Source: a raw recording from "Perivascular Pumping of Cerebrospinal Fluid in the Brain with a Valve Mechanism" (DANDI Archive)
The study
The authors image penetrating branches of the middle cerebral artery in living mice by two-photon microscopy, at two depths (0 and 100 µm), with air puffs to the whiskers as a sensory stimulus. They ask how artery wall motion might relate to movement of cerebrospinal fluid in the spaces around these vessels.

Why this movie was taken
It is one of many similar recordings, collected to follow vessel width before, during and after stimulation; it was not chosen for what it shows and may be uneventful. The animal is a living female C57BL/6JRj mouse, 80 days old, imaged at 0 µm, the upper plane. The single grayscale panel shows FITC dye in the blood, so vessel lumens are bright and their width reports diameter; vessel walls and surrounding fluid are not labelled. The round profile near the centre is the penetrating artery in cross-section; other vessels lie around it. Baseline 0 to 30 s, air puffs 30 to 60 s (protocol timing), no stimulus 60 to 89 s. Each of 178 frames averages 57 raw frames (about 0.5 s), so heartbeat pulsation is not resolved. Contrast is fixed; motion and bleaching are uncorrected. Comb-like edges are a scan artefact. Scale not recorded; the picture may be rotated or mirrored.

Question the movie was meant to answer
Does the width of the penetrating artery's lumen change over the recording, and if so, when and how in relation to the whisker stimulation?

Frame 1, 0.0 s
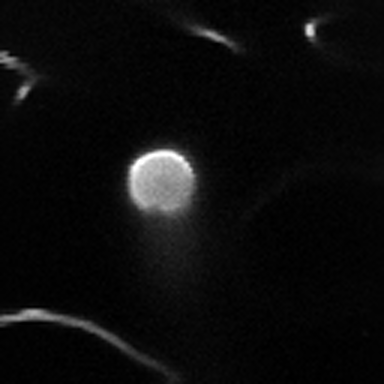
The penetrating artery carries blood from the branches of the middle cerebral artery on the brain surface down into the cortex, and here it is at rest, before any air puff. Its FITC-filled lumen is nearly circular and several times wider than the thin neighbouring vessels, which are probably capillaries or other microvessels crossing the plane. The brighter margin around much of the lumen probably reflects dye-rich plasma near the wall, while red cells, which exclude the dye, dim the core. The faint haze on one side suggests that the artery runs obliquely out of the focal plane there.

The unlabelled wall sets lumen width. In arteries like this, a ring of smooth muscle holds partial tone; when whisker input activates cortical neurons, signals from neurons, astrocytes and endothelium relax that muscle, and the artery typically widens within seconds, bringing more blood. Slow spontaneous tone changes (vasomotion) also occur at rest. Either kind of wall movement could displace fluid in the surrounding perivascular space, which is the study's question, though that fluid is invisible here.

The lumen is open and well filled, with no focal narrowing, but one frame cannot show how much tone the muscle holds. This width is the starting reference, and the rest of the baseline will show how much it wanders unprompted.

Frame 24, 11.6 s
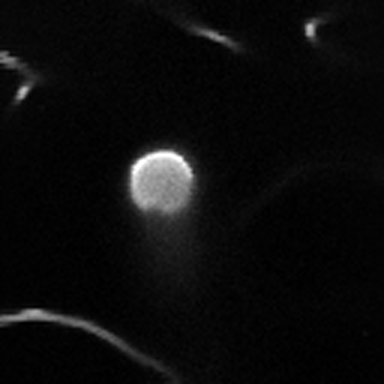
The penetrating artery appears to tighten slightly on its own, well before any air puff. Its lumen holds nearly the same width for about the first 6 s, then narrows gradually, ending roughly 4% narrower from side to side. Both flanks move inward while the neighbouring microvessels keep their positions, so sideways brain movement does not explain it. The other axis shortens by only about 2%; there, one edge fades into the haze of the obliquely running segment and is harder to place.

Smooth muscle in the wall is probably raising its tone a little, as in the constricting phase of vasomotion; a small fluctuation in arousal or blood pressure could do the same. A slight focus shift is an alternative, although the neighbouring vessels show no lasting change in clarity. If the narrowing is real, resting width already drifts by several percent, and a whisker response must be judged against that.

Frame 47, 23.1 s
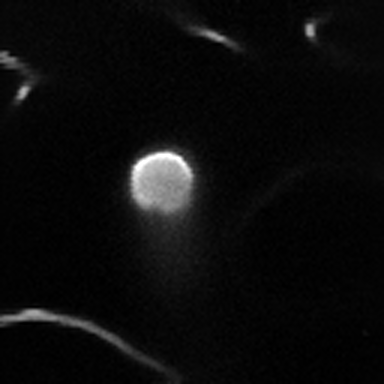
The penetrating artery keeps its narrowed state and tightens very slightly more through this stretch of baseline. Its lumen stays level until about 18 s, then slips by another 1 to 1.5% from side to side and is steady again by 23.1 s. The wall margin opposite the haze also creeps inward. The smooth muscle therefore appears to be adding a little tone and then holding it, with contraction balancing blood pressure.

The lumen has not widened again over about 11 s. Regular vasomotion near 0.1 Hz, inside the 0.05 to 0.25 Hz band studied in the awake mouse brain (PMC12361817), should have shown a rebound by now, so a regular oscillation at that rate fits poorly. A slow, irregular drift in tone or a lasting focus change fits better. The neighbouring microvessels stay in place and about as well filled. Just before the air puffs, this steadier, narrower width is the fairer reference for any dilation.

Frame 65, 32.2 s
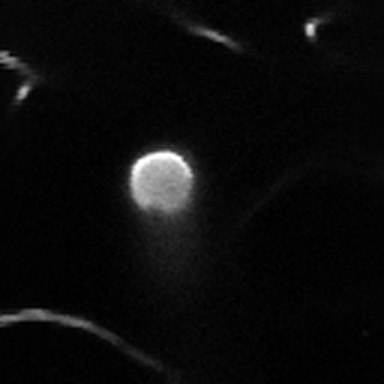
The penetrating artery keeps its steady tone through the end of baseline and has not dilated about 2 s into the protocol's air-puff period. Its lumen is essentially as wide from side to side at 32.2 s as at 23.1 s. In awake mouse barrel cortex, arteriole dilation to a whisker puff mostly starts 1 to 3 s after onset, and some trials show none (PMC7758506), so smooth muscle may only be about to relax, or this artery may respond weakly.

The curved microvessel changes first. Its dye is an even band through baseline and until 30.7 s, but at 31.2 and 31.7 s dark gaps cross it between bright plasma stretches. By 32.2 s the gaps have blurred together, leaving a dimmer, uneven band. Blood cells exclude FITC, so distinct gaps mean that cells or short cell trains moved too little within half a second to be averaged away: flow has probably slowed sharply about a second after the puffs were due to start. Neighbouring microvessels show only brief flicker, which argues against a depth shift. The mouse may have moved in response to the puffs, though its behaviour is not shown.

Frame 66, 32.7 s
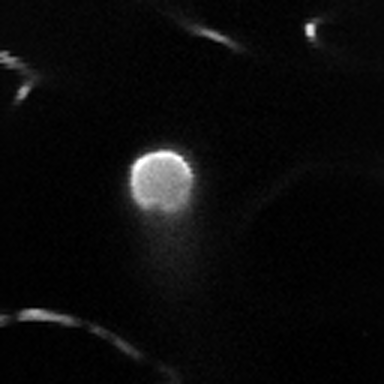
The curved microvessel has probably slowed sharply again or paused for part of this half-second, while the penetrating artery keeps its tone. At 32.2 s the microvessel's dye formed a continuous but dim band; now dark gaps cross its full width, as they did a second earlier, and the plasma stretch between two of them has brightened. Blood cells exclude FITC, and moving cells would blur into an even grey over 57 averaged raw frames, so distinct gaps suggest cells or small cell trains that barely moved. A depth shift would not easily create gaps beside brighter plasma. Brief stalls are known in cortical capillaries, and most last less than 8 s (PMC10495839). A white cell can cause them, but the cause cannot be seen here.

The artery's lumen is unchanged from side to side, so no dilation is evident nearly 3 s into the puff period. One microvessel's slowing soon after the puffs were due to start cannot be tied to the stimulus from a single occurrence.

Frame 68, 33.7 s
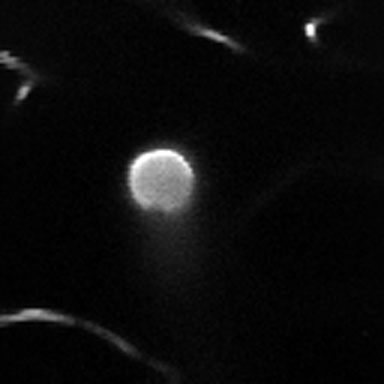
The penetrating artery has begun to widen, probably the first sign of smooth muscle relaxing in response to the whisker puffs. Its lumen is already about 1% wider at 33.2 s and about 4% wider from side to side at 33.7 s. Both flanks move outward, one more than the other, and the margin opposite the haze expands too, while the neighbouring microvessels stay in place, so sideways brain movement does not explain it. The step far exceeds the frame-to-frame flicker of about 0.5%, and it starts about 3 s into the protocol's puff period, a plausible delay for neurovascular signalling. However, it only brings the lumen back to near its starting width and rests on two frames, so spontaneous loss of tone or a focus shift remains possible.

The curved microvessel is still nearly stalled. Its dark gaps sit in almost the same places at 33.2 and 33.7 s as at 32.7 s, only filling in slightly by the end, so cells have barely advanced for about a second. The artery therefore starts to dilate before flow in this microvessel recovers.

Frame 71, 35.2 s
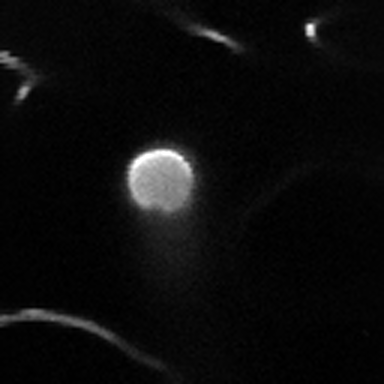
The penetrating artery holds its wider lumen but does not keep dilating. Its side-to-side width stays within about 1% of the 33.7 s value through 35.2 s, so the step now rests on four consecutive frames rather than one. Smooth muscle has probably settled at a slightly lower tone. The timing still suits a small whisker-evoked relaxation, but the lumen is only about back to its starting width, and a spontaneous tone shift remains possible.

The curved microvessel starts moving again about a second after the artery's step. At 33.7 s dim breaks still separate its plasma-rich stretches; by 34.2 s they lie slightly farther toward the far segment, suggesting that cells were creeping forward slowly. From 34.7 s the band is continuous, as expected when faster-moving cells mix evenly with dye during averaging. It remains about a fifth dimmer than before the puffs, so the moving blood may hold more dye-excluding cells than usual. The uneven, slow phase lasted about 3 s in all, from 31.2 to 34.2 s.

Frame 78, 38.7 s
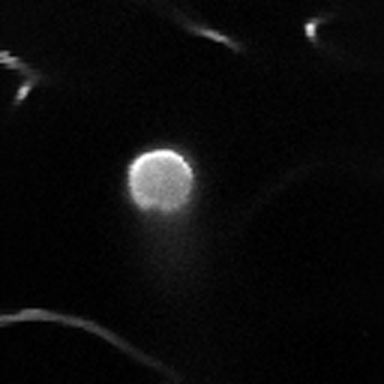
The penetrating artery keeps its relaxed width for several seconds and then starts to tighten, almost 9 s into the protocol's puff period. From 35.2 to about 37.7 s its lumen stays on a plateau within 1% from side to side; it then narrows by about 2% by 38.7 s. Smooth muscle is probably beginning to regain tone although the puffs should be continuing. The dilation has therefore not grown into a large sustained response: either the artery responds weakly, perhaps because it feeds tissue outside the most activated whisker area, or the earlier step was spontaneous. Heartbeat motion, which could also move perivascular fluid, is averaged away.

The curved microvessel stays free of full gaps, but it dims along nearly its whole length from about 36 s, to roughly 60% of its usual brightness, with an uneven moment near 37.2 s. The other microvessels do not dim with it, so a depth shift explains this poorly. A higher proportion of dye-excluding cells in the passing blood is more likely, so its flow has not returned to its resting state.

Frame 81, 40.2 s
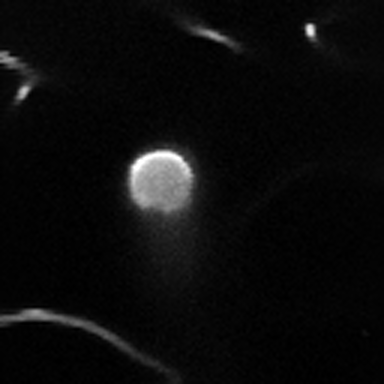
The penetrating artery continues to tighten slowly, 10 s into the protocol's puff period. Its lumen is about 1.3% narrower from side to side at 40.2 s than at 38.7 s, mostly from one flank, and about 3% narrower than on its plateau near 37.7 s. Successive frames fall in the same direction, so this is probably smooth muscle regaining tone rather than flicker. A sustained, growing whisker response has not appeared.

The curved microvessel recovers over the same interval. From about 60% of its usual brightness at 39.2 s, it brightens along its bend and far segment within a second, without gaps. The neighbouring microvessels do not follow, so the change is more likely in the blood it carries, with fewer dye-excluding cells passing, than in its depth. Its recovery while the artery narrows shows that filling of this vessel does not simply track this artery's width.

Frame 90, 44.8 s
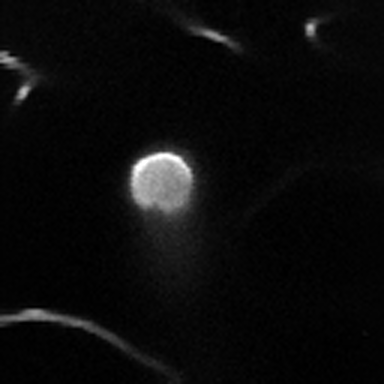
The penetrating artery has tightened again while the protocol's air puffs continue, losing all of its earlier widening. Its lumen is about 3% narrower from side to side at 44.8 s than at 40.2 s and is back at, or slightly below, its width before the puffs. Most of the narrowing is complete by 41.8 s. One flank and the margin opposite the haze move inward. Smooth muscle has probably regained its tone, so the widening that began at 33.2 s was a transient lasting about 8 s, a brief response or a spontaneous fluctuation rather than a sustained whisker-evoked dilation. A small depth change could produce part of this, because the artery runs obliquely.

The curved microvessel stays free of gaps but dims by about a quarter along its length near 42.3 to 42.8 s and recovers within a second, probably as cell-rich blood passes. The small bright vessel dims sharply at 43.3 s and recovers most of its brightness by the next frame, from passing blood cells or brief movement.

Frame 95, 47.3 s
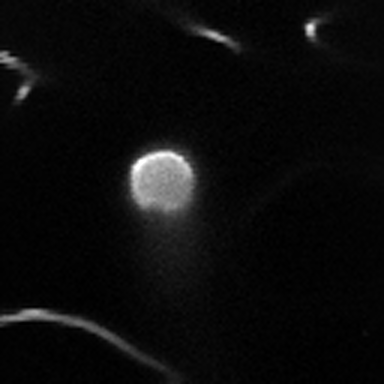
The penetrating artery has stopped tightening and is starting to relax again, about 17 s into the protocol's puff period. Its lumen climbs from frame to frame and is about 3% wider from side to side at 47.3 s than at 44.8 s. The last step, within half a second, is the largest, and the margin opposite the haze moves clearly outward with it. Smooth muscle is probably losing tone for a second time while the whisker input should still be arriving. Frame-to-frame flicker is only about 0.5%, so the rise is real in the image, but one fast step has yet to prove lasting.

Because the artery runs obliquely, a slightly different slice could contribute, but the curved and other in-plane microvessels hold position. The curved microvessel dims by about a fifth near 45.3 s and is back to its usual brightness by 46.3 s, without gaps or another pause.

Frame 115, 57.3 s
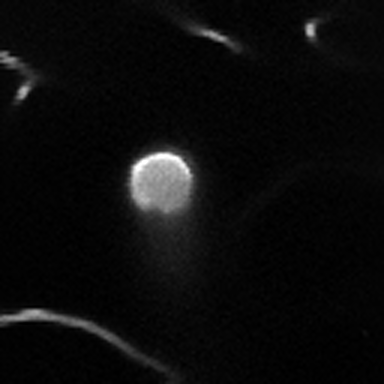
The penetrating artery dilates clearly for a second time during the protocol's puff period, then tightens again before the puffs end. Its lumen widens by another 3% within a second of 47.3 s, making it about 6% wider at 48.3 s than at 44.8 s. It holds that width until about 49.8 s and then narrows steadily, so that by 57.3 s it is about 6% below the peak. Both flanks and the margin opposite the haze move outward and then inward while the neighbouring microvessels stay in place.

Smooth muscle probably relaxed quickly and regained tone slowly. The size, the rise within a second or two and the slow decay match the transient that began at 33.2 s, so this artery may be responding to the whisker input in bouts rather than with one sustained dilation. A burst of movement or arousal, or a spontaneous fluctuation, could look the same. Because the puffs should still be continuing, the decay is not recovery after stimulation.

Depth remains a weaker rival: the elongated microvessel brightens as the artery widens, but the others hardly change. The curved microvessel remains continuous, without another pause.

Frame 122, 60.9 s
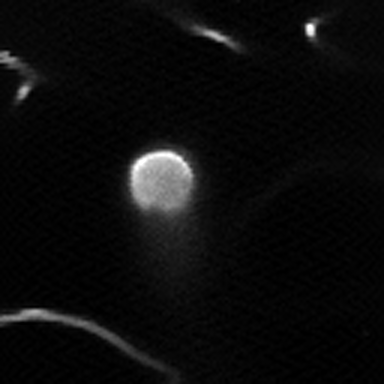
The penetrating artery begins a small relaxation at about the time the protocol's puffs end. Its lumen stops narrowing near 57.9 s, steps up at 59.4 s and is about 2% wider from side to side at 60.9 s than at 57.3 s. Successive frames rise in the same direction, so this exceeds flicker, but it is much smaller than the fast widening near 48 s. Smooth muscle may be losing a little tone. The change starts before the puffs are due to stop, so their end did not trigger it, and one second after they end is too early to judge a post-stimulus response.

The margin opposite the haze moves outward, but the hazy edge moves slightly the same way, so part of the change is probably a shifted slice through the oblique artery. The curved microvessel remains continuous, without another pause.

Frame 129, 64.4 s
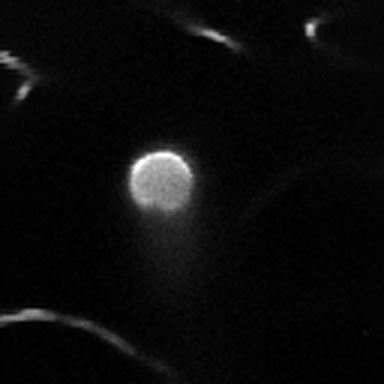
The penetrating artery completes its small relaxation and settles back over the first 4 s or so after the protocol's puffs end. Its lumen is about 1% wider at 61.4 s than at 60.9 s, then eases back, and at 64.4 s it is within 1% of its 60.9 s width from side to side. Neither a marked dilation nor a distinct post-stimulus constriction appears.

The curved microvessel may be slowing again. Its band is even until 63.4 s, its far segment dims at 63.9 s, and by 64.4 s a separate dim stretch lies just past the bend, between brighter ones. Such patchiness suggests a train of dye-excluding blood cells moving slowly enough to escape full averaging. The dim stretch is not as dark as the gaps at 32.7 s, so this is not yet a clear pause. A small depth shift could dim the far segment, but explains alternating bright and dim stretches less well. With the artery nearly steady, a local cause is more likely than reduced arterial supply.

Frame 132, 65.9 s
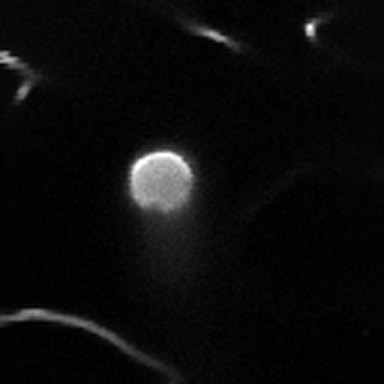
The curved microvessel returns to steady flow after a brief slowing, while the penetrating artery keeps its tone. At 64.9 s the vessel is dim on both sides of the bend, but the far segment is already refilling with dye. At 65.4 s the far segment is even while the bend itself is still dim, and at 65.9 s the band is continuous to its far end. Blood cells are probably again moving fast enough to blend with plasma during averaging. The uneven phase lasted about 2 s, from 63.9 to 65.4 s, and never formed full dark gaps, so it was probably a partial slowing or a dense passing train of cells, milder than the pause near 32.7 s. The vessel refilled piece by piece, which argues against a depth shift as the sole cause.

The artery's lumen is at most 1% narrower from side to side. Nearly 6 s after the protocol's puffs end, smooth muscle shows no clear post-stimulus response, and the microvessel's recovery needed no visible change in this artery.

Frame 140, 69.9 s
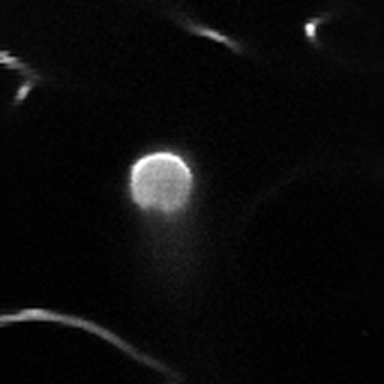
The penetrating artery shows no clear change in tone about 10 s after the protocol's puffs end. Its lumen is about 1% narrower from side to side at 69.9 s than at 65.9 s. The margin opposite the haze sits slightly farther in, but the intervening widths waver by nearly as much, so this is at most a hint of tightening. Smooth muscle is probably holding the wall near a balance with blood pressure. Neither a delayed dilation nor a distinct post-stimulus constriction has appeared, as expected if the puffs left little lasting relaxation here.

The curved microvessel stays continuous, without the dark gaps or alternating patches of its earlier slow phases, so its recovered flow has lasted about 4 s. It dims by about a tenth for a single frame at 68.9 s and recovers, probably from a passing group of cells. A small depth shift could contribute to the artery's tiny narrowing.

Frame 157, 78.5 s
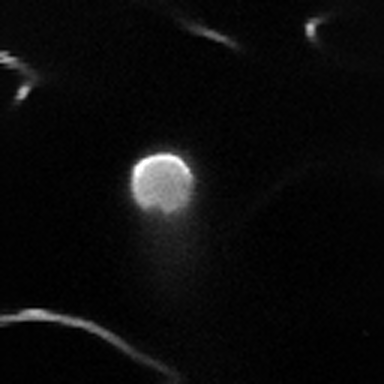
The penetrating artery nearly holds its tone from about 10 to nearly 19 s after the protocol's puffs end, tightening only very slightly. Its side-to-side width drifts down by about 1% between 69.9 and 78.5 s, mostly by 72 s, and the margin opposite the haze creeps inward. Smooth muscle shows neither a delayed relaxation nor an abrupt late constriction, as expected if the puffs left little lasting effect on this wall. This is nevertheless the narrowest the lumen has been, about 7% below its starting width.

A slight shift in depth could contribute, because both flanks of the artery move the same way by a very small amount. The elongated microvessel and the small bright vessel also dim, but both flicker strongly from frame to frame, so passing blood cells could explain them as well.

The curved microvessel stays continuous apart from a brief, mild dimming near 78.0 s, so flow there shows no sign of another pause.

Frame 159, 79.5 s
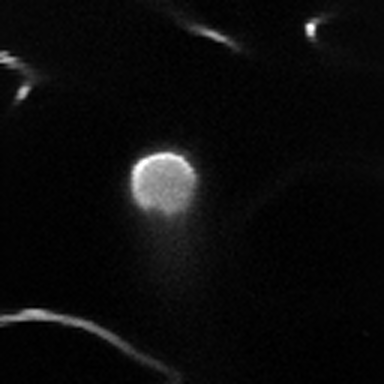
The penetrating artery widens fairly quickly, probably because its smooth muscle relaxes, though no puffs have been scheduled for over 19 s. Its lumen gains about 2% from side to side by 79.0 s and is roughly 5% wider at 79.5 s than at 78.5 s. One flank moves outward and the margin opposite the haze shifts slightly out, while the other flank and the curved microvessel hold position, so a sideways shift of the whole tissue does not explain it.

This step resembles the fast widenings that began near 33.2 and 47 s in size and speed, so the artery can apparently make such changes without stimulation, which weakens a whisker-evoked reading of the earlier steps. A spontaneous fall in tone or a brief change in arousal is more likely than a delayed response.

Depth could still contribute, because the elongated microvessel brightens as the artery widens, although its brightness also flickers from frame to frame. One more second would show whether the widening lasts.

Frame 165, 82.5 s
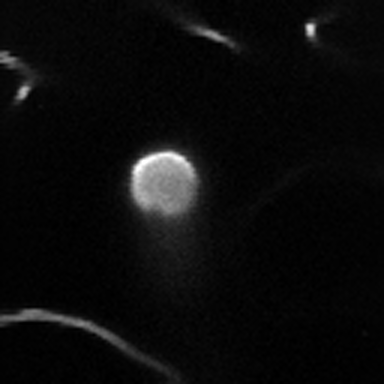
The penetrating artery keeps its newly widened lumen, so its smooth muscle has probably settled at a slightly lower tone rather than relaxing for a moment. The width gained by 79.5 s lasts through six more frames, and by 82.5 s the lumen is perhaps another 1 to 2% wider from side to side. The upper and lower edges also lie slightly farther apart, which suits dilation better than a simple sideways shift, although the lower edge remains hard to place.

The pattern again resembles the step at 33.7 s: a quick rise followed by a near-plateau. Because this one persists more than 20 s after the protocol's puffs end, spontaneous tone change remains the likeliest explanation, and the earlier step cannot be confidently assigned to the whiskers.

The curved microvessel stays continuous, with only slight dimming at the end. The elongated microvessel fades a little too, so a small depth shift could contribute to the final gain.

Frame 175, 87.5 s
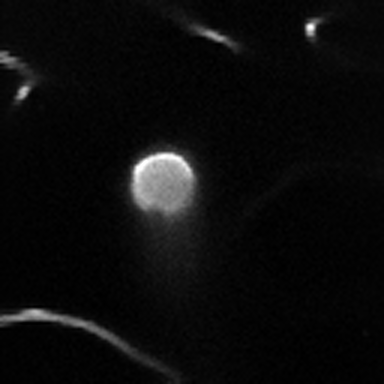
The penetrating artery gives back most of its recent widening, probably because its smooth muscle regains tone. The lumen narrows gradually and is about 4 to 5% narrower from side to side at 87.5 s than at 82.5 s. Both flanks and the margin opposite the haze move inward, which a sideways shift of the tissue would not produce, although the flank that had expanded retreats most. The plateau therefore lasted only a few seconds, followed by a slow decay, as in the earlier transients. With the stimulus off for over 20 s, this rise and fall shows that the artery can vary by several percent unprompted, about as much as during the puffs, so a whisker-evoked response remains unproven.

The curved microvessel slows again for about 2.5 s. A dark gap lies upstream or downstream of its bend in turn, before the bend at 83.0 s and just past it at 84.0 s beside brighter plasma, and the bend itself is dim at 85.0 and 85.5 s. The band is continuous again from 86.0 s. Slow cells or cell trains probably passed, as in the pause near 32.7 s, but now without stimulation.

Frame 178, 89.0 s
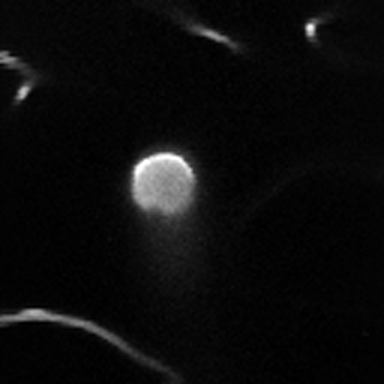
The penetrating artery ends the recording at a steady, slightly tightened tone, so the constriction after 82.5 s has levelled off. Its lumen stays within about 1% from side to side from 87.5 to 89.0 s. The curved microvessel remains continuous, so its flow has not paused again.

Over the whole recording, the lumen varied by up to about 7%. It narrowed by about 5% during baseline, then widened by about 5% in three fast transients, each followed by a slower return: from about 33 s, from about 47 s, and from about 79 s. The first two fell within the protocol's puff period and had each decayed while the puffs should still have been continuing; the third came over 18 s after they ended. Smooth muscle probably relaxed in short bouts against a slowly changing tone, with small depth shifts perhaps adding to the apparent changes. The first two bouts could be whisker responses, and the first has a suitable delay, but one trial cannot separate them from an unprompted change of the same size.

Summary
A penetrating artery carries blood from the brain surface into the cortex, and smooth muscle in its unlabelled wall sets the lumen width. Here that width varied by up to about 7%. It narrowed by about 5% during baseline, mostly between 6 and 20 s. It then made three fast widenings of about 5 to 7%, each complete within about 2 s, held briefly and lost over 5 to 10 s. The first began near 33 s and was gone by about 42 s; the second began near 47 s, peaked at 48 to 50 s and was gone by 57 s; the third began near 79 s and had largely decayed by 87.5 s. Each returned the lumen only to about its starting width. A small 2 to 3% rise also spanned the end of the puffs, and the lumen was narrowest, about 7% below its start, near 77 s. Smooth muscle probably relaxed in short bouts. Meanwhile the curved microvessel slowed or paused from 31.2 to 34.2 s, stayed dim until about 40 s, and slowed again at 63.9 to 65.4 and 83.0 to 85.5 s.

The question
The lumen width does change. Two of the three fast widenings fell in the puff period, the first starting about 3 s after the protocol's onset, close to the 1 to 3 s typical of awake mouse barrel cortex (PMC7758506). Neither lasted through the puffs, and the third came over 18 s after they ended, so timing alone cannot prove a whisker response here. Other recordings help: in a second recording of this artery, dilations again rose at about 33 and 46 s, and a deeper-plane recording of the same mouse showed a larger one starting at about 32 s. A whisker contribution to the first widening is therefore likely. However, the second recording also had dilations during baseline and after the puffs. Depth shifts were not corrected and the artery runs obliquely, but in-plane microvessels held position. Heartbeat motion is averaged away.

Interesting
1. The curved microvessel developed dark gaps from 31.2 s, about a second after the puffs were due and before the artery widened, with similar episodes at about 64 and 84 s. Slow blood cells, perhaps behind a white cell, could do this. I am fairly sure flow slowed, but unsure why. In the second recording the same vessel also broke into gaps before the puffs, so they need no stimulus. Fast line scans with labelled white cells would test the cause.

2. The artery dilated in repeated bouts with a fast rise and slow decay, during and after the puffs. Movement or arousal could drive them; locomotion robustly dilates cortical arteries in awake mice (PMC7556878). I am sure the bouts look alike, but not that they share a cause. Repeated trials with sham puffs, pupil tracking and movement recording would help.

3. The artery widened mainly toward one side in the first bout and the opposite side in the third, and its profile stayed displaced at 89.0 s compared with 69.9 s, while the curved microvessel stayed in place. The artery may move relative to the surrounding tissue, which could matter for perivascular fluid, but a changed slice through an oblique vessel is equally plausible. My confidence is low. Fast volume imaging with labelled wall and perivascular fluid would separate these.

